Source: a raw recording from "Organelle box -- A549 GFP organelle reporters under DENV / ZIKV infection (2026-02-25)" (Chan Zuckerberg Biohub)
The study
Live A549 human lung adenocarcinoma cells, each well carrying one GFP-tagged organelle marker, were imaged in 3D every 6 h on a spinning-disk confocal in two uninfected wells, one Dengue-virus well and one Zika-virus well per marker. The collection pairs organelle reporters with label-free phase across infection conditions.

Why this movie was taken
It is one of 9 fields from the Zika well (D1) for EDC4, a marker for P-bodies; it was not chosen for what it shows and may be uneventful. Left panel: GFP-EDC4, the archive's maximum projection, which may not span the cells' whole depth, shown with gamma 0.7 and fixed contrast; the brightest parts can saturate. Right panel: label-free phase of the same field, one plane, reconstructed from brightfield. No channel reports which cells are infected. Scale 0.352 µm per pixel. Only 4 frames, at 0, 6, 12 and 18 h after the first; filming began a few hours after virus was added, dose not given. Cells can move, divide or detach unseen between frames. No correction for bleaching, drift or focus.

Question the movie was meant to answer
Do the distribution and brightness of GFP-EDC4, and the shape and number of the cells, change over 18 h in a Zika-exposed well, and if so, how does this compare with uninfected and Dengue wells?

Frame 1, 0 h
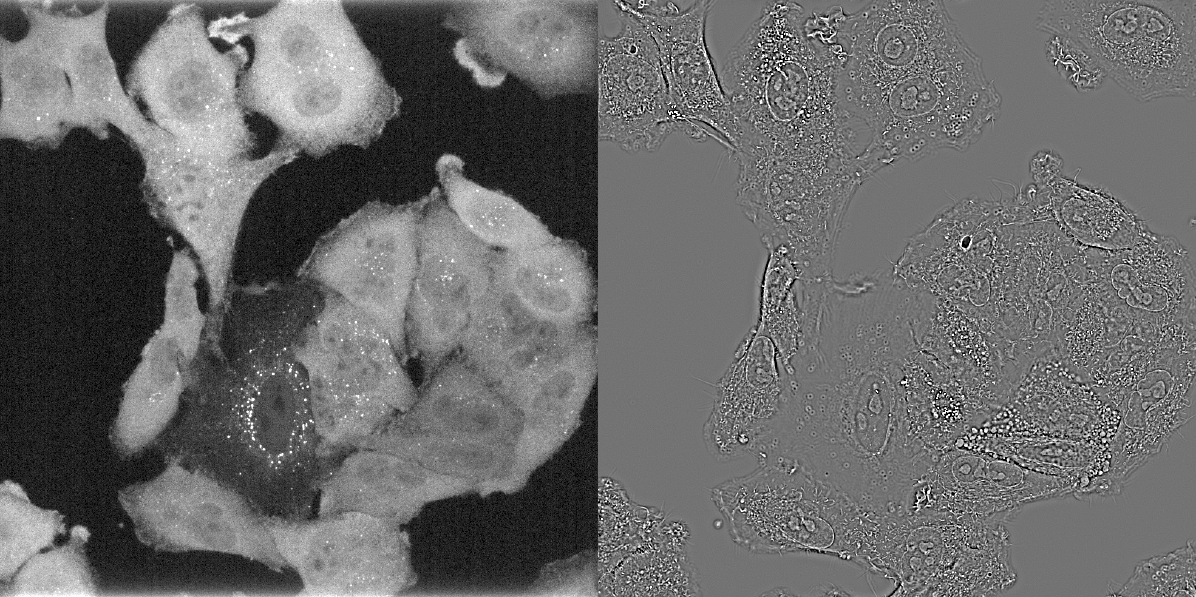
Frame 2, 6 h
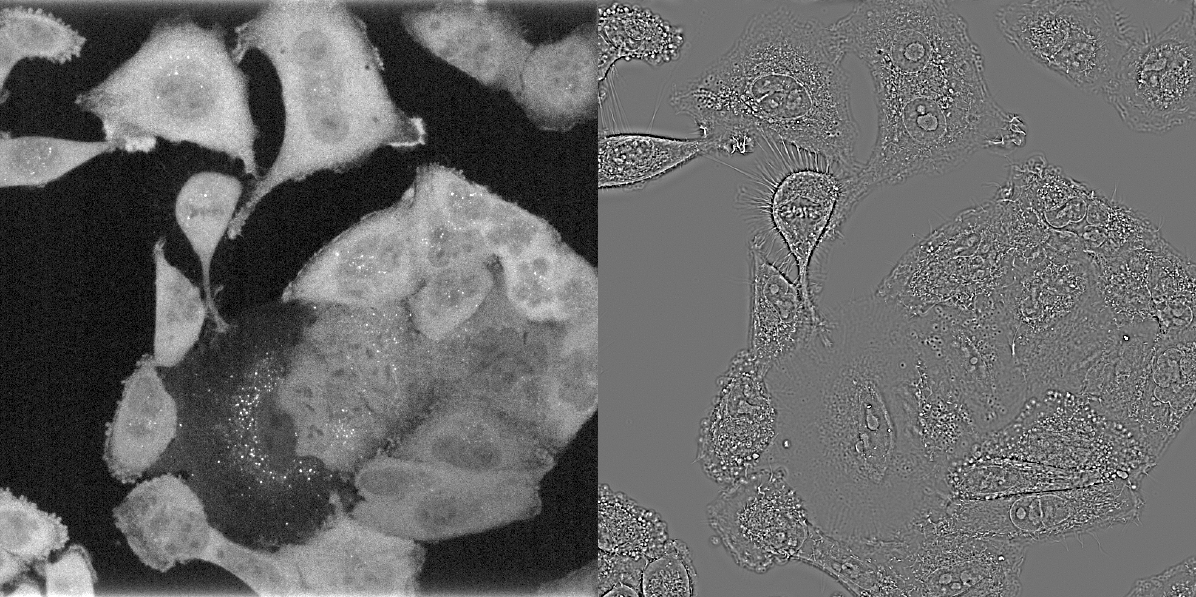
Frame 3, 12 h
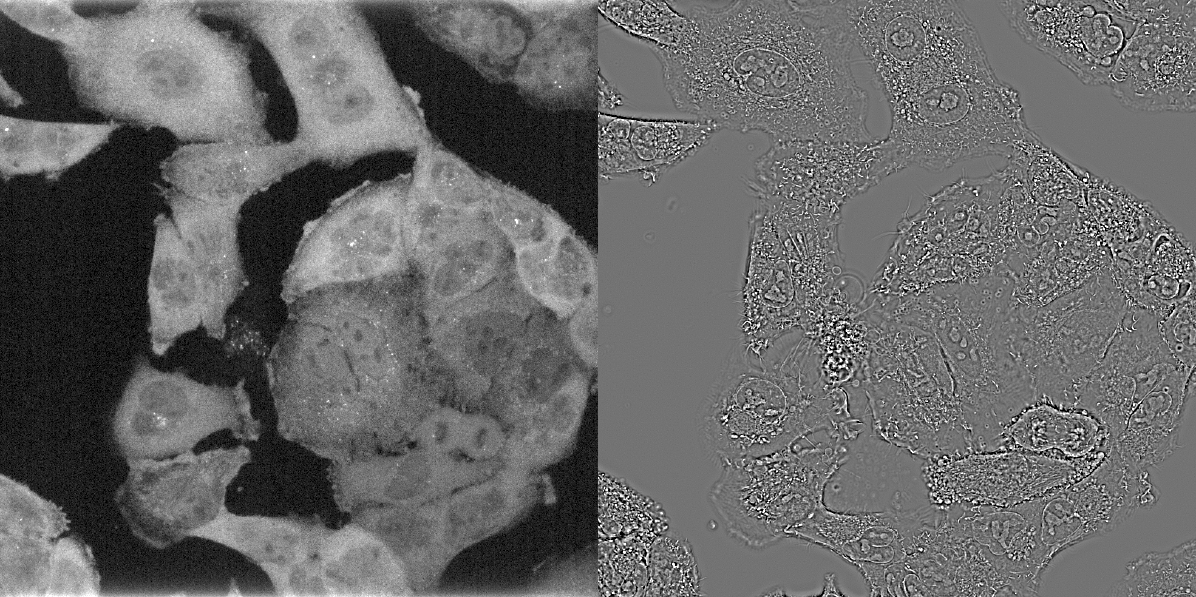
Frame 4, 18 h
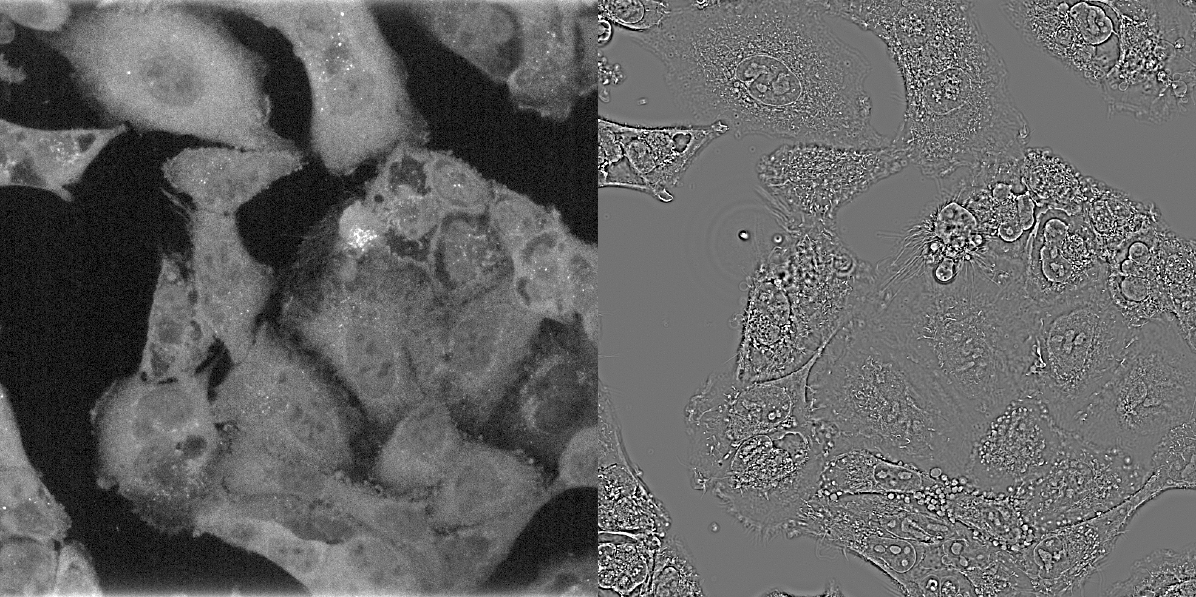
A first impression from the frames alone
A still-attached vacuolating cell gains a cluster of EDC4 puncta between its vacuoles. Seen: this cell, or the one occupying its place, shows only a few puncta at 6 h and one obvious bright punctum at 12 h. By 18 h it holds EDC4-poor compartments and a tight group of puncta beside one of them, while still elongated and attached. The nearby probable daughters keep few puncta and no large vacuoles. Inference: EDC4 condensation may accompany vacuolation before any collapse, for instance through translational repression or ER stress. Squeezing of cytoplasm between vacuoles or autofluorescent lysosomes could mimic it. An increase would run against the P-body shrinkage reported for related flaviviruses.

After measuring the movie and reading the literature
Bright EDC4 dots beside vacuoles, one cell
In one cell of a Zika-exposed well, a small group of EDC4 dots appeared beside the nucleus in the same 6 h interval as large hollow compartments, but over three Zika fields 8 of 17 vacuolated cells and 7 of 24 other cells had five or more dots, too weak a difference to say that the two go together.

The deciding tests cannot be run here: there is no P-body co-marker, no infection reporter, no untagged cell and no 3D stack. The one association test that I could run was not convincing.

Seen, in one cell at the left edge: at 12 h even cytosolic EDC4-GFP and one bright dot; at 18 h GFP-poor compartments outlined in phase and a group of dots between the nucleus and one compartment. Spots above z=5 number 3, 4 and 10 at 6, 12 and 18 h, against 1 inverted spot, but at z>4 density does not rise over 6 h. By coordinates, 6 of the 10 lie at or near a compartment, where an edge can be scored as a spot. Five of 10 exceed the sampled 18 h cytosol maximum, 2 of 10 that of 12 h. Two nuclear outlines at 12 h against one at 6 h leave the cell's identity open.

Could the processing have made it? A maximum projection can bring together dots from different depths and hide others, and cannot place dots between vacuoles in 3D. Exclusion should not lift it above the cytosol level (inference), so a few dots are probably real concentrations. Falling cytosolic signal can raise relative contrast. The excerpt is one cell chosen by eye, with 6 h gaps.

Does it go with vacuoles? In three Zika fields at 18 h, 8 of 17 vacuolated and 7 of 24 other cells had five or more spots. Median raw density was 0.67 against 0.44 per 100 um2 (p=0.036), higher in 3 of 3 fields; with a brightness criterion 0.37 against 0.20 (p=0.36), higher in 2 of 3. Outlines were unblinded and cells share one well. Against ordinary variation, interior spots rise from 12 to 18 h in 3 of 3 Zika fields and 1 of 3 others, and one uninfected field has no clusters. For it, clusters occur in the other uninfected field and the Dengue field, where I noticed no large vacuoles, and the densest Zika_3 cells were classed non-vacuolated.

Untested: cause and mechanism, including translational repression, ER stress and infection itself. The nearest paper opened reports juxtanuclear aggresome-like clusters in Zika-infected A549, without EDC4 in the passages returned; vacuolation is known, and DCP1b P-bodies are reported in infected A549. No paper comes with the record, and ten searches did not return this pairing. What is left as new is one cell's coincidence in time; ordinary variation leads at about 45%, and the association is neither shown nor excluded.

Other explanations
(a) Compartment edges, or cytoplasm between small organelles, scored as dots: about 30%. For: 6 of 10 spots lie by a compartment, granular phase texture, ribbon-like signal. Against: the brightest dots exceed the sampled cytosol maximum, which exclusion alone should not do in a maximum projection (inference). (b) EDC4 condensation or gathering of P-bodies linked to vacuolation or infection stress, perhaps in an aggresome-like zone: about 20%. For: timing, raw density in 3 of 3 Zika fields, 12-18 h counts. Against: lost with the brightness criterion; dense cells without vacuoles; no co-marker and no infection reporter. (c) Autofluorescence or other non-EDC4 signal: about 5%; needs untagged cells, cannot be tested here. Noise is unlikely (1 inverted spot against 10).

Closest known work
Nearest opened: PMC13288479 (passages): Zika and West Nile induce asymmetric juxtanuclear aggresome-like clusters in A549; same cell line and virus, similar place, but viral replication vesicles and ubiquitinated proteins, no EDC4 in the passages returned. PMC13336449 (opened, a check, passages): in Zika-infected A549 at 24 h viral sfRNA colocalises with DCP1b, so P-bodies are present; no vacuoles or live EDC4 in the passages. PMC6971992 (opened) and PMC7508361 (opened): ER-derived vacuolation in Zika-infected cells; no EDC4 result in the passages. PMC6613768 and PMC5531678 (opened): Zika and stress granules; P-bodies appear mainly in cited titles. Emara and Brinton 2007 known only by its title in a check, not opened. PMC3545066: tried, not in the collection. Left as new: only the pairing in time of EDC4 dots with vacuoles in live cells, untested as an association.

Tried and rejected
Whole-field density at z>5 per 10,000 px: 0 to 18 h it falls in all six fields (Zika_0 12.8 to 6.2, Zika_8 9.0 to 7.0, Zika_3 10.9 to 9.0, U1_5 13.9 to 4.8, U2_7 9.3 to 2.8, Dengue_3 10.6 to 5.8); 12 to 18 h it rises slightly in 3 of 3 Zika fields (6.0 to 6.2, 6.1 to 7.0, 8.0 to 9.0) and falls in 3 of 3 others (7.4 to 4.8, 4.1 to 2.8, 6.3 to 5.8). That is against my leading account, but is not per vacuolated cell: inverted spots are also many (0.8-7.1), confluence differs, and the collapsing cell in Zika_0 and debris in Zika_3 contribute. Windows with five or more spots at 18 h: 1.3, 0.4, 5.2% in Zika; 0.5, 0, 1.6% in U1_5, U2_7, Dengue_3. The detector does find a visible case: 7 clusters at 0 h in Zika_0, which holds an obvious punctate cell. Not run: blinded outlines, 3D counts, vacuolated-cell tracking, per-cell counts in control wells.

